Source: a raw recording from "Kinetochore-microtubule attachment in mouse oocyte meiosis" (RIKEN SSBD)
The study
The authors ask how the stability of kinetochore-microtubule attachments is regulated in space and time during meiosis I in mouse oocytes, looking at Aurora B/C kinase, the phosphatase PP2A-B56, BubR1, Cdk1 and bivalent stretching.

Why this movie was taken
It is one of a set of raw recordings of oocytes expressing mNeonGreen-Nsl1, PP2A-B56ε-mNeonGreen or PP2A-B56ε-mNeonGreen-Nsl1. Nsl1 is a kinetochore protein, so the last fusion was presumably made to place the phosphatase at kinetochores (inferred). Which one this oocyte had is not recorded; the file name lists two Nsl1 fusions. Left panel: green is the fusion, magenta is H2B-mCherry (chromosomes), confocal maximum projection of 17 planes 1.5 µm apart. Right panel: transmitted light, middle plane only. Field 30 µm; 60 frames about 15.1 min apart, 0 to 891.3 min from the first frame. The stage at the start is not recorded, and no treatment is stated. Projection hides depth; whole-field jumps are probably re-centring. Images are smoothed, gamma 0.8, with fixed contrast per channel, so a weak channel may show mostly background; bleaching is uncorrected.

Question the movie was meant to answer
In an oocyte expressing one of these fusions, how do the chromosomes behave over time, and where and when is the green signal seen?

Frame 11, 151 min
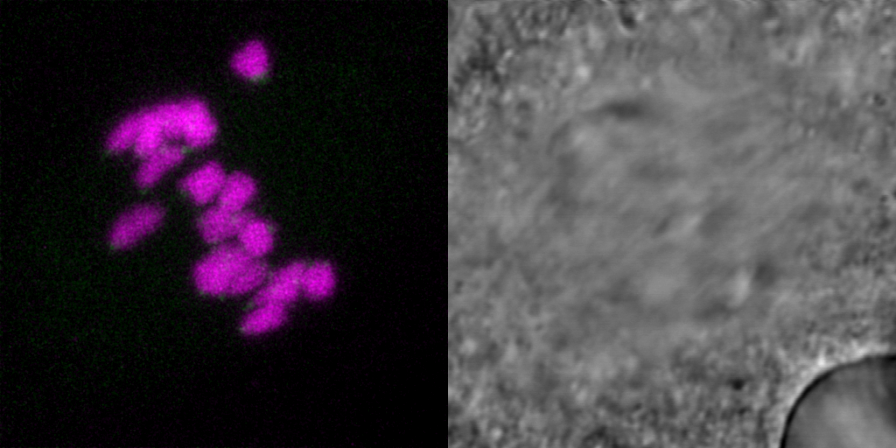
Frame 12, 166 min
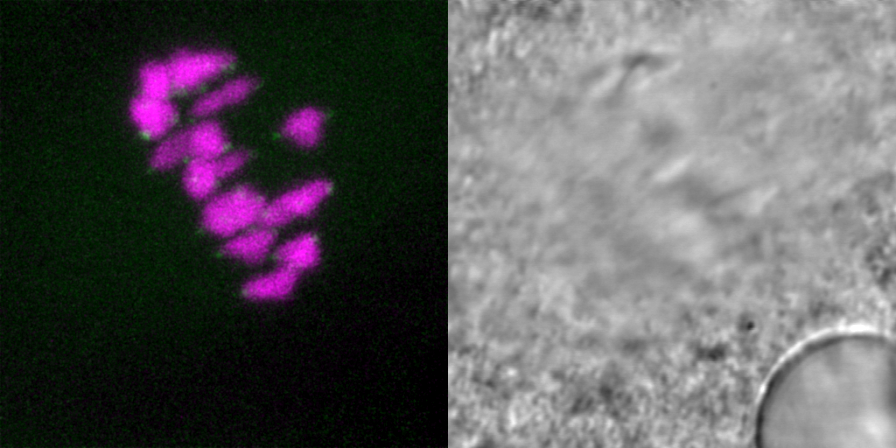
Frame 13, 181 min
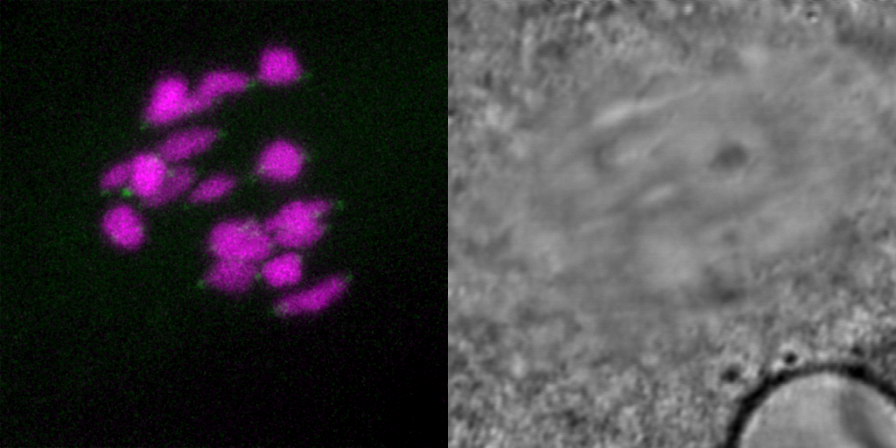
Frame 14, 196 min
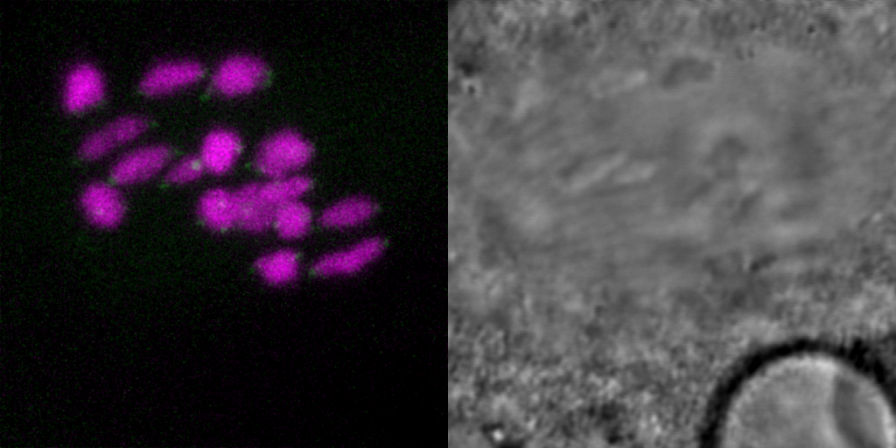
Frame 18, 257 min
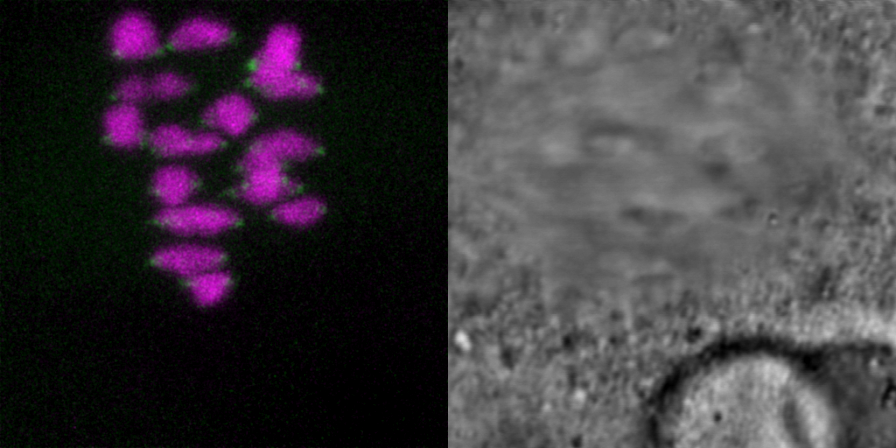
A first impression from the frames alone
One kinetochore focus may stay brighter than the rest for over two hours. In the sampled frames from 181 to 317 min, one fusion focus stands out from its neighbours. Each time it lies on the same side of a compact, bright bivalent, often slightly beyond the chromatin edge. By 257-317 min that bivalent is peripheral and still poorly integrated. The notes treat the foci as one population. If the same kinetochore is involved, one homologue may carry a larger or less stably attached kinetochore. If the fusion contains PP2A-B56, it could instead be recruiting more phosphatase through BubR1. Two merged kinetochores, or a difference in centromere size between homologues, would also fit. Linking it across 15-min gaps, especially 242-257 min, is inference.

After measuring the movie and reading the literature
One green spot outshines the rest, then fades
In one mouse egg cell (1 of 4 movies), a single green spot near one chromosome pair was about two to four times brighter than a typical spot in nine consecutive images over two hours, then blended in with the others; whether it is an unusual kinetochore or a small clump of the tagged protein cannot be told from these images.

In meiosis I each paired chromosome (bivalent) of the mouse oocyte presents a kinetochore at either end. In this oocyte, whose green fusion is unrecorded, the first reader saw one focus that seemed to stay brighter than the rest for over two hours.

First, what is missing. The kinetochore reading needs the z-stack, a second marker, the fusion's identity and faster imaging; none is available. The identity test that could be run went mostly against a continuous track: position alone links the bright focus in 6 of 11 steps, and three jumps of 3.9-5.1 µm exceed what 90% of foci do at those steps.

The brightness itself is real. In 9 of 9 frames from 166 to 287 min one focus ranks first, at 2.4-4.1 times the median integrated signal. It is unsaturated. A sustained outlier is absent in 3 of 3 other movies, although isolated frames there reach 1.52 times the runner-up (2 of 44 in L1), and two of those movies are largely saturated. It is no longer brightest at 302-317 min, when other foci pass it in peak signal.

Could the maximum projection have made it? Not by overlap of two ordinary foci in at least 4 of 9 frames, where even the two brightest others do not add up to it. Three could, and in frame 20, where two other foci lie within 1 µm, projection may contribute. Projection also hides the depth needed to link frames. No averaging was applied beyond the supplied smoothing, and all frames were measured.

I infer one persistent object, at about 70%. From 257 min it sits where one kinetochore of a bivalent should be, opposite a partner. Its excess over the partner goes 2.5, 2.1, 1.3, 1.3, 1.1, then 2.65 when the partner is weak, so the fading is not clean. A kinetochore with a transient excess of fusion is my first choice (about 45%); a clump of fusion near a kinetochore (about 30%) fits almost as well. Unstable attachment is untested: the late bivalent looks like other compact ones at the belt edge.

The abstract describes progressive PP2A-B56 recruitment and no single outliers; the full paper and Figure S5E could not be read. The nearest paper opened, PMC6063951, shows stable kinetochore asymmetry in every hybrid oocyte. What is left as new is a transient excess at one focus in one cell, not found in seven searches, which is a narrow look.

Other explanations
1. A small aggregate of the fusion beside or on a kinetochore (about 30%). For: fairly steady signal (18.9k-24.2k at 166-242 min), jumps of 4-5 µm, a gap position in frame 15. Against: signal is 30k in frame 18, and it later stays with one bivalent. Nothing here separates it from the kinetochore reading.

2. Different kinetochores taking turns (about 15%). For: position-only links fail in 5 of 11 steps. Against: sustained single outliers are absent in 3 of 3 other movies.

3. Overlapping kinetochores in projection (about 10%). Two ordinary foci: in 4 of 9 frames (13, 14, 15, 18) even the two brightest other foci do not add up to it. In frames 16, 19 and 20 two could, and three random foci could in any frame (chance of reaching its signal 0.05-0.94). Repeated triple overlap is unlikely, but frame 20, with two foci within 1 µm, may well be boosted.

4. Fixed centromere size difference between homologues (part of the kinetochore reading; unlikely). Against: partner excess 2.5 to 1.1 over frames 18-22; none in other movies. For: it is 2.65 again in frame 23.

5. Less stable attachment recruiting phosphatase through BubR1: untested. Late host foci are about 2.8-3.2 µm apart and face inward, arms outward, like other compact bivalents at the belt edge (positions).

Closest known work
PMC6063951 (opened, passages read), the nearest: C57Bl/6 x SJL hybrid mouse oocytes, two bivalents per oocyte with homologues differing in centromere size and Spc24 kinetochore signal, seen in all hybrid oocytes. Same: kinetochore asymmetry within a bivalent in meiosis I. Differs: fixed, repeated in every oocyte, different protein. Left as new: only a transient excess at one focus in one oocyte, cause unknown.
PMC7072534 (opened, passages read): review; SAC proteins go to unattached kinetochores, and BubR1-bound PP2A-B56 accumulates in meiosis I independently of tension. Same: possible recruitment route. Differs: no persistent single outlier in the passages read.
PMC6398977 (not opened, abstract): B56 isoforms at centromere or kinetochore. Relevant to localisation only.

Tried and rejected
Following the focus before frame 12: outliers in frames 6 and 8 (top/median 2.4 and 3.5) could not be linked. Following it after anaphase: no link in frames 25-34. Proving identity by registration and position-only matching: failed in 5 of 11 steps. Gaussian-fit volumes: unstable in crowded frames, so aperture sums were used. Chromatin distance in frames 14 and 20 falls over overlapping chromatin. Fisher test: rejected, frames are dependent. Claim that other movies never exceed 1.30: withdrawn after measuring every frame.

